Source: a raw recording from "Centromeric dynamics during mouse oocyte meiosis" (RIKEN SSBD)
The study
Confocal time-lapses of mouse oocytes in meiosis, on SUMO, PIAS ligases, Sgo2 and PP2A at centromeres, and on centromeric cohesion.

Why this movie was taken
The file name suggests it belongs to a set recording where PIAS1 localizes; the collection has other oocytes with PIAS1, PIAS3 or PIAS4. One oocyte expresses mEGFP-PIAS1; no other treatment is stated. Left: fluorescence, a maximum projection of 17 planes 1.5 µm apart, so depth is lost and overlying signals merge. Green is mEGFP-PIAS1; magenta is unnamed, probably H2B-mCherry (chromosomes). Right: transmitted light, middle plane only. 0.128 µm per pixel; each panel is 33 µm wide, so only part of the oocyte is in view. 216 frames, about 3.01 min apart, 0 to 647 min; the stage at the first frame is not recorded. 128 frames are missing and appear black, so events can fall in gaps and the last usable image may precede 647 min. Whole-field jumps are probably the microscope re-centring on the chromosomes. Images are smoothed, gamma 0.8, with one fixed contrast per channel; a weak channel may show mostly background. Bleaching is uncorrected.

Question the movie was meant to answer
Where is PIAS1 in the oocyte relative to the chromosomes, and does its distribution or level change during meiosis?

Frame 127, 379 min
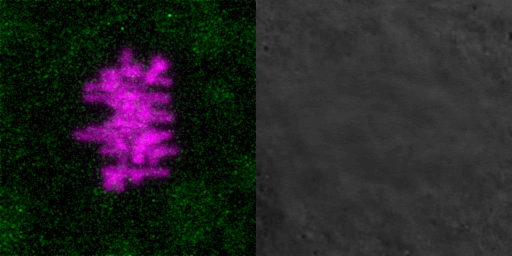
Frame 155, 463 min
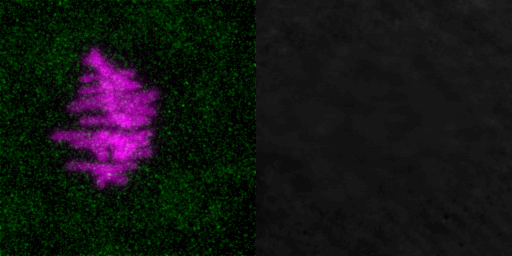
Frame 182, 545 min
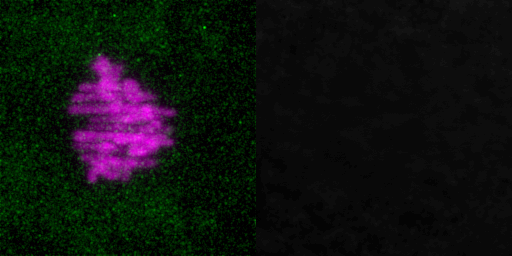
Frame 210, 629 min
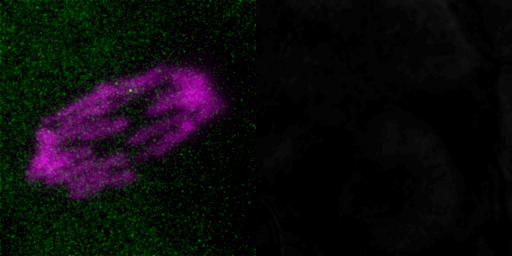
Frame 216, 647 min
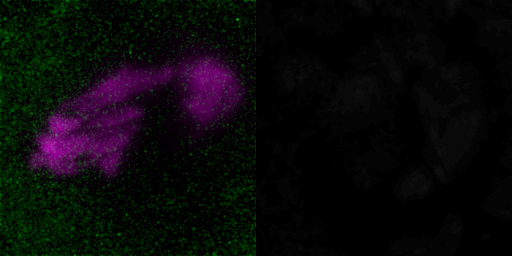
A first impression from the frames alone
Slow, uneven homologue separation with long stretched arms and a possible late bridge. Seen: at 578-608 min many thin strands span the gap between polar chromatin masses. At 629 min most have parted, and at 647 min one edge strand still nearly reaches the opposite set. Known: arm cohesion is cleaved at anaphase I onset and homologues normally clear the middle much faster; another oocyte with the same fusion had two clean sets within about 12 min of an intact plate. Inference: leftover arm cohesion, DNA entanglement, soft chromosome axes or merotelic attachment. SUMO is known to act on topoisomerase II and cohesion regulators, but the clean oocyte argues against tagged PIAS1 being sufficient. Light damage late in a long recording is also possible.

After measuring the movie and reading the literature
One odd egg cell's stretched chromosomes part slowly
In one mouse egg cell, paired chromosomes were still not clear of each other more than an hour after they began to part, while all three other dividing cells examined had parted within about 18 minutes; the odd cell also began with an immature-looking nucleus and thinner chromosomes, but whether these caused the delay is untested.

The cause of this finding could not be tested: there is one affected cell, no label for cohesin, condensin or kinetochores, and only projections. What follows separates what is seen from what is guessed.

Seen: homologue separation was slow in 1 of 4 anaphase I divisions measured. In PIAS1 L12 the plate is intact at 563 min and dividing at 578 min, yet about a quarter of the chromatin still lies in the central third at the last frame, 84 min after the last plate. The same measurement falls to 0.16 or less within 6-18 min in PIAS1 L2, PIAS1 L4 and PIAS4 L7, and to nearly zero in the last two. Two further movies never reached anaphase.

Most of what spans the gap is not bridges. By about 608 min many strands are trailing arms with gaps between their tips, 7.0-9.4 um long against 3.6-5.5 um in the two side-view controls (hand-picked chromosomes). One edge figure with a bright centre looks like a lagging pair. The claimed bridge at 647 min is not shown; that frame is partly out of focus. Projection can join sets that are apart in depth, so connectedness alone proves little, but it cannot create sharp long arms at 578-614 min. Missing frames limit timing to within about 15 min.

L12 also differed earlier. In the first 30-90 min after envelope breakdown its chromosomes were thinner (1.09 um against 1.36-1.42) and its skeleton longer than in its three siblings. Against this, side-view L4 nearly matches its width later, and L12's dividing arms are no thinner than L4's. Its nucleus lacked the chromatin ring round the nucleolus seen in four ringed cells, though automated ring values overlap in a few misfitted frames, and it broke down late. This resembles the NSN configuration.

Inference: poorly compacted, soft chromosomes were stretched by the spindle, perhaps because the oocyte was immature. Residual arm cohesion, entanglement or higher PIAS1 dose remain possible. PIAS1 expression is not sufficient: 2 of 2 dividing siblings were clean, but dose cannot be compared across movies. Light damage is less likely, since L2 divided cleanly at nearly the same time.

The nearest paper opened, PMC4016838, reports slower meiosis and missing post-breakdown condensation in NSN oocytes, but all of those analysed reached MII, which counts against a strong defect. What is left as new is one stretched, slow anaphase in an NSN-like cell. The record gives no result and the source paper was not found. The first reader's description holds, except for the last bridge; its list of causes is undecided. It is a lead, not an effect.

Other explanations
1. Residual arm cohesion (incomplete separase action), about 25%. FOR: asynchronous parting and a knobbed bivalent-like figure. AGAINST: does not itself explain early thin chromosomes. Untested; may act jointly.
2. Unresolved DNA entanglement (topoisomerase II), about 10-15% alone. FOR: also expected to affect compaction (established knowledge). AGAINST: many arm tips end bluntly with gaps. Untested.
3. Excess tagged PIAS1, about 15%. FOR: L12 stayed longest in GV and may have accumulated more. AGAINST: L2 and L4 with the same fusion divide cleanly (2 of 2); L9 has normal width, though it never divided. Contrast is set per movie, so dose cannot be compared.
4. Light damage, under 10%. AGAINST: L2 began anaphase at about 535-541 min, near L12's 563-578, and was clean. True light dose is unknown; transmitted light dims in all four PIAS1 movies.
5. Merotelic attachment, under 5% as main cause: would affect few chromosomes; kinetochores not labelled.
6. Projection, focus or missing frames: cannot make the long sharp arms or the slow clearing at 193-205; can make 'one connected object' and does spoil 216 and partly 210-211.

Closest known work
Nearest opened: PMC4016838 (passages), time-lapse of SN and NSN mouse oocytes. Same: NSN has later breakdown, later MI plate, no post-breakdown condensation as in SN; 14.3% against 55% reached MII within the recording. Differs: every oocyte analysed reached MII; passages read say nothing of chromosome width or stretched anaphase. Left as new: a stretched, slow anaphase I in one NSN-like cell.
PMC8082495 (passages): NSN oocytes have lower breakdown and polar-body rates. Differs: no chromosome mechanics in the passages read.
PMC12871464 (passages): hybrid oocytes whose bivalents fail to separate because SGO2 overprotects arm cohesin. Same: incomplete parting live. Differs: genetic cause, lagging chromosomes.
PMC2938479 (search abstract only): yeast chromosomes stretch under residual cohesion and recoil by condensin.
PMC2562520 (search abstract only): condensin II loss gives anaphase I bridges in fly males.
PMC11379054 (condensin dysfunction in hybrid mice): tried, not in the open collection. Houlard 2015 on condensin and chromosome rigidity in mouse oocytes is recalled only; search did not return it.

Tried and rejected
Extent and strand coherence near onset depend on view angle; used only for rough rates. Midzone strand counts are dominated by sister chromatids and overlap; no number is claimed, and L4 and L2 also show many strands just after onset. Two L12 frame-193 profiles and one L2 profile ran into neighbours. Texture did not separate the cells. Long metaphase as cause rejected: breakdown to anaphase about 425-470 min in L12, against about 500 (L2), 400 (L4), 425 (PIAS4). PIAS1 dose comparison impossible. Nucleolus fitting failed in PIAS3 L6 and single frames elsewhere. By eye PIAS3 L6 also looks ringless, but it never broke down, so it cannot test the idea.

